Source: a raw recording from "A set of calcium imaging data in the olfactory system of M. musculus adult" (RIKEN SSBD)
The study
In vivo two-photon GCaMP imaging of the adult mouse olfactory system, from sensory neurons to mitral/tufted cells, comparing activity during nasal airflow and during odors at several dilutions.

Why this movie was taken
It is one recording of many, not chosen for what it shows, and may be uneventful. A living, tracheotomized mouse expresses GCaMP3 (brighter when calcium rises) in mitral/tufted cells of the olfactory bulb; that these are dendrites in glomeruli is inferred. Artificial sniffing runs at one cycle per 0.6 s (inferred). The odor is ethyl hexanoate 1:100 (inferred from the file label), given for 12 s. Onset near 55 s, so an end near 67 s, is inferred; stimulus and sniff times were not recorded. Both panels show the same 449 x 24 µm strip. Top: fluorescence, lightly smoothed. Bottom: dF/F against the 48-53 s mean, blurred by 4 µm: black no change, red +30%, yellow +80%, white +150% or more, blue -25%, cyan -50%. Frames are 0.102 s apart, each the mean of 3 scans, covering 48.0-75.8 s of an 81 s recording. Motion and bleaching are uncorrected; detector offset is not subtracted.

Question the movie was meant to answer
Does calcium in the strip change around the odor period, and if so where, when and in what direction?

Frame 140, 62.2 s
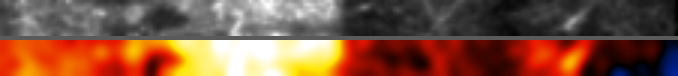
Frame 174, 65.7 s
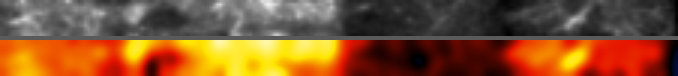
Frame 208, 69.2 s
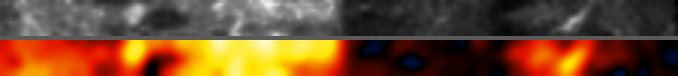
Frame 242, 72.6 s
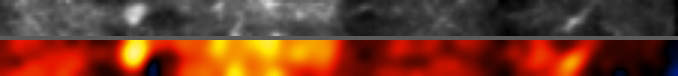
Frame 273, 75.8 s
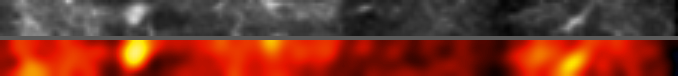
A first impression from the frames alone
The early-fading stretch regains a sniff rhythm about twice its pre-odor size. Seen: after lying near baseline at 69–70 s, this stretch climbs to about +15% by 72.6 s and +34% near 74.5 s, with about 24% swings per sniff; its highs at 72.5 and 75.0 s and lows at 73.3 and 75.8 s are plain. Notes: three repeat trials show the late return. Inference: sensory neurons silenced by strong odor recover while residual odor remains, so each sniff drives them in a favorable range; alternatively, airflow sensitivity is raised after odor or inhibition is withdrawn. The return takes several seconds, much longer than GCaMP3 decay, so sensor kinetics do not explain it.

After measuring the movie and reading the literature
A smell-timed rhythm grows back after odor ends
In four of four repeat trials of one field, a patch of mouse smell-circuit tissue that fired strongly and then faded during a strong odor pulsed with each artificial sniff about twice as strongly a few seconds after the odor should have ended, half a sniff cycle out of step with its pre-odor rhythm and with the timing it had during the odor.

Olfactory bulb output tissue pulses with nasal airflow even without added odor. Here every stretch does so before odor, at 1.67 Hz and nearly in step. Ethyl hexanoate at about 55 s strongly activates one patch (columns 365-485), which fades within seconds although odor presumably continues to 67 s.

The late return is real in 4 of 4 trials of this one field. The cycle-averaged level is lowest near 69-70 s, rises by 70.6-71.3 s and reaches +21 to +35% at about 74-75 s. The sniff swing grows 1.9-2.3 times; the separately decoded gray panel agrees, as do 32 of 32 sub-blocks of the patch, while other stretches stay at 0.88-1.32. Motion, saturation and repeated frames do not explain it, and averaging three scans can only shrink a swing.

The first reader could not see the timing. The patch is out of step with the far-right stretch, used as the sniff clock, in 0 of 40 pre-odor cycles but in 44 of 44 odor, 20 of 20 just-after and 24 of 24 late cycles. Its phase moves by nearly half a cycle, about 0.3 s, and the late timing matches the odor period. "Regains" is therefore wrong: it regrows an odor-period rhythm, not its airflow rhythm. That argues against raised airflow sensitivity, one of the reader's alternatives, and favours the other: input silenced or adapted by strong odor recovers while falling residual odor still drives it. Swing at a given mean is about twice as large in recovery as in decline, and 22 of 24 late troughs lie above baseline. Sensor decay cannot produce a rise.

The cause is untested: no odor trace, blank trial, other dilution or sensory-terminal movie was available, and odor end is inferred. Several measurements fit imperfectly. The left stretch returns only to within 21-61 degrees of its earlier phase. The middle stretch overshoots its odor phase after 67 s and stays inverted without growing. In trial 6 swings elsewhere shrink to 0.39-0.61 just after 67 s, so sniff drive may be disturbed then. A circuit rebound or afterimage is not excluded.

The nearest paper opened, PMC13066794, reports long post-odor glomerular activity; the passages read do not describe a delayed return with odor timing. PMC4585128 reports peripheral habituation lasting minutes, slower than this return. The likely source, Iwata et al. 2017, is known here only by its title, which concerns phase coding of odor identity. What remains possibly new is the delayed, doubled, odor-timed rhythm in one patch: a new case of known processes.

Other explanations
1. Airflow sensitivity raised after odor. For: swing doubles. Against: opposite phase in 4/4 trials, while D-F return near pre-odor phase. About 5%.
2. Bulb circuit: inhibition withdrawn, rebound, or network afterimage without residual odor. For: C alone doubles, takes seconds, post-odor glomerular activity is published. Against: plain rebound need not keep odor timing; nothing here excludes it. About 22%.
3. Sniff-locked lateral inhibition cutting antiphase troughs. For: could explain the small antiphase swing near baseline at 67-70 s, where troughs fall below baseline in several cycles. Against: growth comes with rising mean and troughs as neighbour B declines. About 8%.
4. Motion, focus, display or sampling artefact. Against: two panels agree, 32/32 sub-blocks, sharp patch boundary, four repeats. About 3%; focus along depth was not measured.
5. GCaMP3 decay: cannot make a rise after a trough of seconds. Rejected.

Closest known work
Nearest opened: PMC13066794 (passages). Mouse glomerular and locust OFF responses persist long after odor, anticorrelated with ON responses. Same: post-odor activity for seconds. Differs: PID-checked odor timing; the passages read show no sniff-phase analysis, and here an ON-responding patch returns. Left as new: the delayed doubled rhythm with odor-period timing, in one patch.
Iwata 2017 (no PMC id, not opened): likely source; phase coding per title; late return unknown.
PMC4585128 (passages): 30 s odor reduces later glomerular responses for minutes, attributed to sensory neuron adaptation. Differs: probe pulses after minutes, not a return within 4-7 s; its slower recovery is awkward for a quick peripheral recovery here.
PMC7378796 (passages): sniff-locking and odor-evoked phase shift in putative mitral cells; no late return in passages read.
PMC3027679 (passages): nasal airflow entrains M/T cells in rats; no post-odor return found.
PMC11908152 (passages): some glomeruli are submaximal at the highest concentration; amplitude only.
PMC4672005 (passages): M/T timing changes with concentration and adaptation.
PMC6597857 (passages): artificial-inhalation timing by cell type.
PMC9352350 (passages): sensitivity map, nothing relevant found.
PMC3761593 (afterimage paper cited): could not be opened.

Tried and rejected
Colour clipping, gray saturation, duplicate frames and lateral shift. Clock drift: F inverted in none of the 128 cycles scored. Chance rhythm: off-frequency controls are much smaller. One bright structure driving the patch: 32/32 sub-blocks agree. Whole-strip gain change: other stretches stay at 0.88-1.32. Retracing of decay: hysteresis instead.
Processing: each frame averages 3 scans (about 6 samples per cycle), which reduces but cannot create a swing. A heartbeat aliased to sniff frequency cannot be checked without raw scans; it would not readily respect a patch boundary. The 4 µm blur mixes edges only. Unsubtracted detector offset understates dF/F and prevents an exact fractional gain. The excerpt stops at 75.8 s, so the end of the return is unseen. A static baseline does not alter phase.
Not run: another dilution (not in the list). A check was refused because the search quota was spent.

